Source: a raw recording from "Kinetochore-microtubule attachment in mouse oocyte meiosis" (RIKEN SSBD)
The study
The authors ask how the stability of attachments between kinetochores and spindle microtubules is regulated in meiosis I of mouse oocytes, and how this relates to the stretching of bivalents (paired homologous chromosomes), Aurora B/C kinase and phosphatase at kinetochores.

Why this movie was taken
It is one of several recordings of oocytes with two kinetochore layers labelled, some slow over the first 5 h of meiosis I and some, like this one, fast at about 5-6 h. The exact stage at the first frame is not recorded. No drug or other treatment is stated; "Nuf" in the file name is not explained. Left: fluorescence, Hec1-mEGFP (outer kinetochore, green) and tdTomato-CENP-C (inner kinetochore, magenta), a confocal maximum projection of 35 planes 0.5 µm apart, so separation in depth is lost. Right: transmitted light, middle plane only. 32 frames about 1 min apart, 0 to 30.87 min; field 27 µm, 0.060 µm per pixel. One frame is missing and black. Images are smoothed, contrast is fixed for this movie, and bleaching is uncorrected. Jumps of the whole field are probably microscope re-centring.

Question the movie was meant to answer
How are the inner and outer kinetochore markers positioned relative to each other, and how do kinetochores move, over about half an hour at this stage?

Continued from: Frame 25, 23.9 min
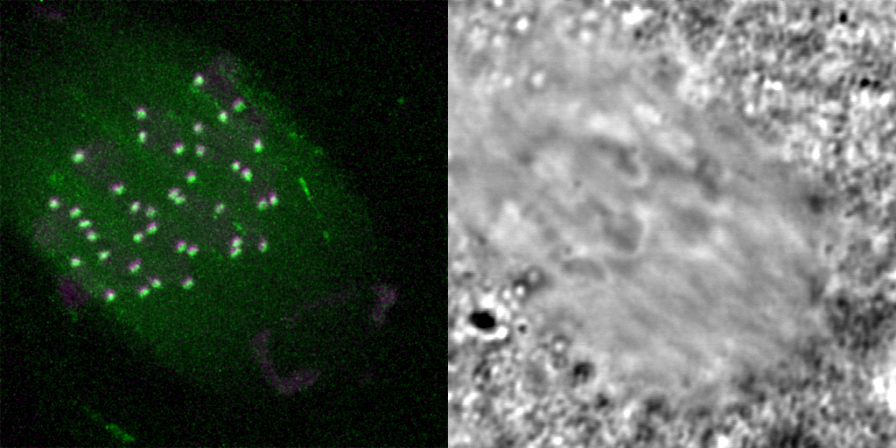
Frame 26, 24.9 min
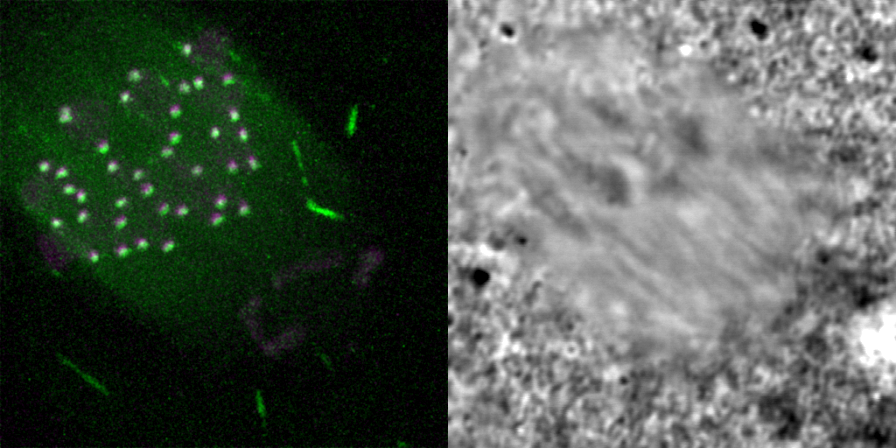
Hec1-coated filaments are now scattered through the cytoplasm at several angles, while the spindle keeps its bivalents stretched. After allowing for the roughly 2.4 µm shared shift, the broken flank fibre persists, but a bright rod about 2 µm long now lies at an angle near its pole-side end, and another appears farther out. The streak beyond the opposite flank holds nearly 4 µm. Such varied orientations suggest surplus Hec1 on free microtubule bundles, or Hec1 assemblies, not only spindle fibres. New assembly, movement or entry into the imaged depth could each explain the additions.

The outermost pairs span about 3.0–3.1 µm, within earlier fluctuations, and no homologs separate. Near one flank, two close kinetochore pairs seem to open from about 0.6–0.7 to 1.2–1.7 µm, again fitting sliding or roll.

The CENP-C-channel arc at the broad pole is more continuous, strengthening the case for a persistent ring-like structure. Long striations, probably microtubule bundles, sharpen toward that pole, consistent with a changed depth or tilt.

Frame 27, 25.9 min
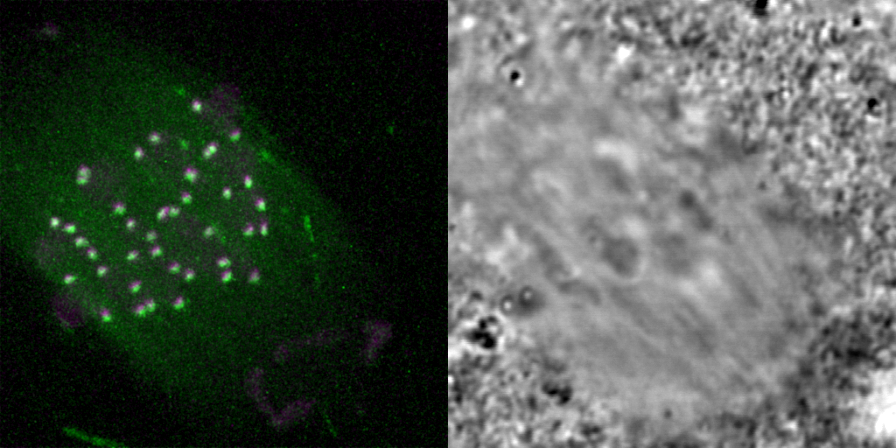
The spindle begins to turn in the imaging plane while its bivalents stay linked and under bipolar pull. The belt moves about 3.7 µm, mostly shared with cytoplasmic granules, but the CENP-C-channel polar material moves a further 0.5–0.8 µm, nearly all of it across the spindle axis. The gap from belt to pole changes by only about 0.2 µm, so this half has not clearly lengthened. A swing of a few degrees would give this, the pole moving farther than the belt because it lies farther from the pivot, and the bivalents at the flanks lean the same way. The arc itself keeps its shape, supporting a coherent polar structure.

The outermost pairs still span about 2.9–3.1 µm and no homologs separate, so there is no anaphase. Several close kinetochores draw together, one pair from about 1.3 to 0.7 µm, again fitting tilt or sliding.

The angled Hec1 rods beside the flank disappear although the shift would leave them in the field, while the flank fibre persists in pieces. The streak beyond the opposite flank is thicker and has swung in angle. Such free assemblies are probably mobile or short-lived, or are leaving the imaged depth.

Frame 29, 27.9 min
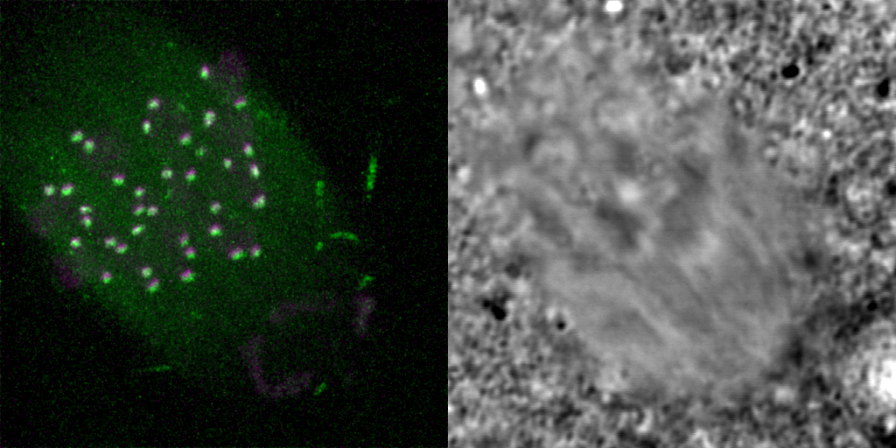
The spindle goes on turning in the imaging plane, while the bivalents stay linked and stretched. After allowing for the shared shift, the CENP-C-channel arc lies a further 0.6–0.8 µm to the same side, across the spindle axis, and the long axes of both outermost bivalents have swung about 5° in the matching direction. Pole and bivalents leaning together point to rotation of the whole spindle, not to the pole sliding by itself. The belt-to-pole gap shortens by about 0.5–1 µm, so spindle lengthening is not supported; some tilt may add to the turn. The arc keeps its open shape.

The outermost pairs span about 2.8 µm, within earlier fluctuations, and no homologs separate. Two kinetochores near one flank close progressively from about 0.9 µm to overlap, while a near-overlapping pair across the belt opens to about 0.9 µm, fitting roll or sliding.

Hec1 assemblies turn over faster in the cytoplasm than along the flank. A branched cluster appears at 26.9 min beyond one flank, near the earlier thick streak, and is largely gone a minute later. Opposite, the flank fibre persists in pieces while new straight and curved rods appear farther out. Short-lived microtubule bundles or depth changes could explain both.

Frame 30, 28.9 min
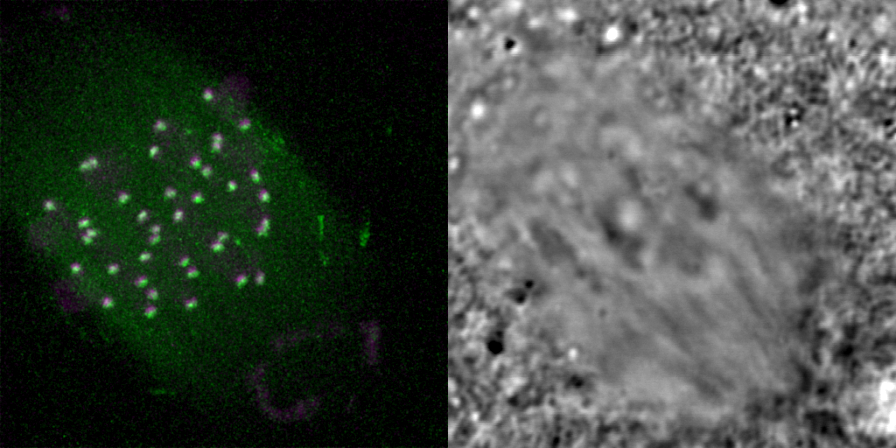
The spindle is in a steadier pose, holding its bivalents stretched while a few kinetochores slide locally. The CENP-C-channel arc and the belt now move nearly together, sharing a shift of about 1.5 µm with nearby granules, so the turn of the past minutes has largely stopped; the pole has not swung back. This fits a brief rotation of the whole spindle better than continuing pole movement. A similar patch comes back into the field near the opposite pole, again fitting material at both ends.

The outermost pairs still span about 2.8 µm and no homologs separate. Near one flank, two neighbouring kinetochores appear to open from about 1.0 to 2.2 µm as one joins an adjacent group; two others close from 1.3 to 0.6 µm. Sliding, oscillation or residual roll could explain these, and crowding leaves identities tentative.

The Hec1 flank fibre looks more continuous, about 3 µm long, while the curved rod outside it disappears, again suggesting bundle turnover or depth change. Sharper transmitted-light striations in the broad half, probably microtubule bundles, indicate that depth did change.

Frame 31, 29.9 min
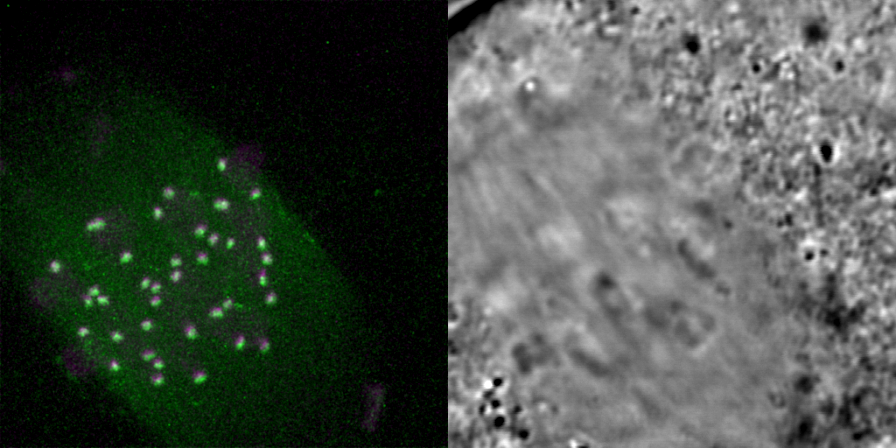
The imaged plane cuts the spindle at a different depth, bringing individual bivalents into focus while they stay linked and under bipolar pull. In transmitted light, a dark body that was compact now resolves into a rod about 2.7 µm long, lying along the spindle axis between two kinetochores about 3.0 µm apart near one flank. It is probably a stretched bivalent, with the chromatin joining its homologs seen directly. The outermost pairs still span about 2.6–2.8 µm and no homologs separate.

Allowing for the roughly 4 µm shift shared with the polar patches, one near-overlapping kinetochore pair opens to about 1.2 µm while another closes from 0.8 µm to near overlap, fitting roll or sliding. One broad-pole patch remains, but the arc's rim inside the field is no longer seen, while a faint elongated patch shows again beside the opposite pole; striations in the broad half blur and sharpen toward the opposite pole. The exchange between poles repeats the earlier ones and fits a depth shift, though tilt is not excluded.

The cytoplasmic Hec1 fibres vanish although the shift would keep them in the field, through loss or depth change, while a thin flank line persists. A dark curved border appears beyond the opposite pole, as at 10–12 min, possibly the oocyte edge.

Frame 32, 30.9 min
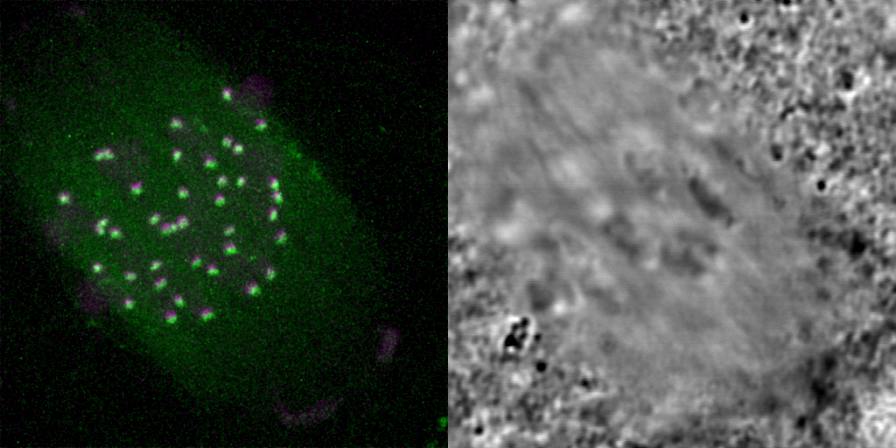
The bivalents end the recording as they began it, linked and stretched across the spindle. The outermost pairs still span about 2.7–2.8 µm and no homologs separate. The chromatin rod seen a minute ago persists in transmitted light between kinetochores now about 2.7 µm apart, strengthening that pairing.

Allowing for the roughly 4 µm shift shared with polar material, several neighbouring kinetochores open, one pair from about 1.3 to 1.9 µm, while three central ones line up within about 1.1 µm. This again fits local sliding plus tilt.

Most kinetochores show Hec1 displaced from CENP-C by about 0.14–0.17 µm in one common direction, whichever pole they face, so that part is channel misalignment. It happens to point partly toward the broad pole and exaggerates the layering on that side. Within the two outermost bivalents, where a common shift cancels, the Hec1 spots still lie about 0.08–0.12 µm farther apart than the CENP-C spots, or 40–60 nm poleward at each end. That is the order expected if the microtubule-gripping layer faces the pole on both homologs, although one frame is close to the measuring error.

A second CENP-C-channel patch re-enters at the broad pole, about 6 µm from the first, so that polar material was at least partly outside the field at 29.9 min. Hec1 spots brighten along one flank, through bundle turnover or depth change.

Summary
The meiosis I spindle pulls the paired homologs of each bivalent toward opposite poles. Because the homologs remain linked, pulling stretches the bivalent instead of separating it. Throughout 0–30.9 min, about 40 kinetochore spots were resolved, as expected for 20 bivalents with fused sister kinetochores. The outermost pairs averaged 2.7–2.8 µm (roughly 2.3–3.1), no homologs segregated, and a chromatin rod lay between paired kinetochores at 9–16 and 29.9–30.9 min. This fits late prometaphase or metaphase I.

Within this steady stretch, kinetochores shifted locally, typically by a few tenths of a micrometre per minute, sometimes by 1–2 µm; one edge kinetochore moved about 2 µm inward between 4 and 5 min. The belt narrowed from about 15 to 12.4 µm between its outermost bivalents by 18.9 min, then widened to about 13. The Hec1-filled body slimmed from about 17.7 to 15.3 µm, mostly after 13 min, through real narrowing or changing depth. At 24.9–27.9 min the spindle turned several degrees in the plane. Most larger displacements were shared with cytoplasm.

Hec1 also marked changing fibres, probably microtubule bundles, along the flanks, briefly among bivalents (22.9 min) and in the cytoplasm (notably 19.9 and 24.9 min). CENP-C-channel material formed an open arc at the broad pole at 0–4, 9, 19.9–20.9 and 23.9–28.9 min (not at 2 min).

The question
The movie answers this partly. Hec1 and CENP-C overlap at nearly every kinetochore. Most of their visible offset, about 0.14 µm, has the same direction at all kinetochores, in all frames and in two other oocytes, so it is channel misalignment. Comparing the two ends of the outermost bivalents cancels it: Hec1 then lies about 45 nm poleward of CENP-C at each kinetochore (standard error about 4 nm, positive in 92% of measurements). This is a projected average from smoothed images, not a true three-dimensional layer distance.

Kinetochores make small, often reversible movements, larger along the spindle axis than across it, while bivalents stay stretched and anaphase does not begin. Projection, roll, crowding and one-minute sampling limit tracking. Attachment stability and Aurora B/C or phosphatase activity were not measured.

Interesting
1. *Free Hec1 assemblies.* Straight, bent or branched Hec1 fibres appear and vanish outside the spindle (4, 19.9, 24.9, 26.9 min). Other oocytes of the series show them too, and one filmed from earlier has a dense network around the nucleus and in early prometaphase that has mostly gone by about 5 h. They may therefore be leftovers of surplus tagged Ndc80 complex on cytoplasmic microtubules. I am sure they recur, but not of their composition or whether depth explains their turnover. Test with a tubulin marker, endogenous-level tagging, nocodazole and full stacks.

2. *Polar CENP-C-channel material.* The broad-pole arc and an elongated patch beside the opposite pole are never strong together (for example 18.9 against 19.9 min), while bivalent spans do not follow them. Material at both poles entering and leaving the imaged depth fits this best; tilt is not excluded. Another oocyte of the series also shows polar patches. MTOC material is plausible, but bleed-through or autofluorescence could contribute. Test with pericentrin staining, uninjected or untagged oocytes, and untagged tdTomato.

3. *Movement without lasting stretch change.* Bivalents shift and the belt narrows while clear spans stay nearly constant, suggesting that both homologs' fibres adjust together. I am moderately confident for flank pairs; roll could mimic much of the belt narrowing, but would not alone slim the spindle body. Test with faster 3D tracking relative to both poles, with and without kinesin or microtubule-dynamics inhibition.

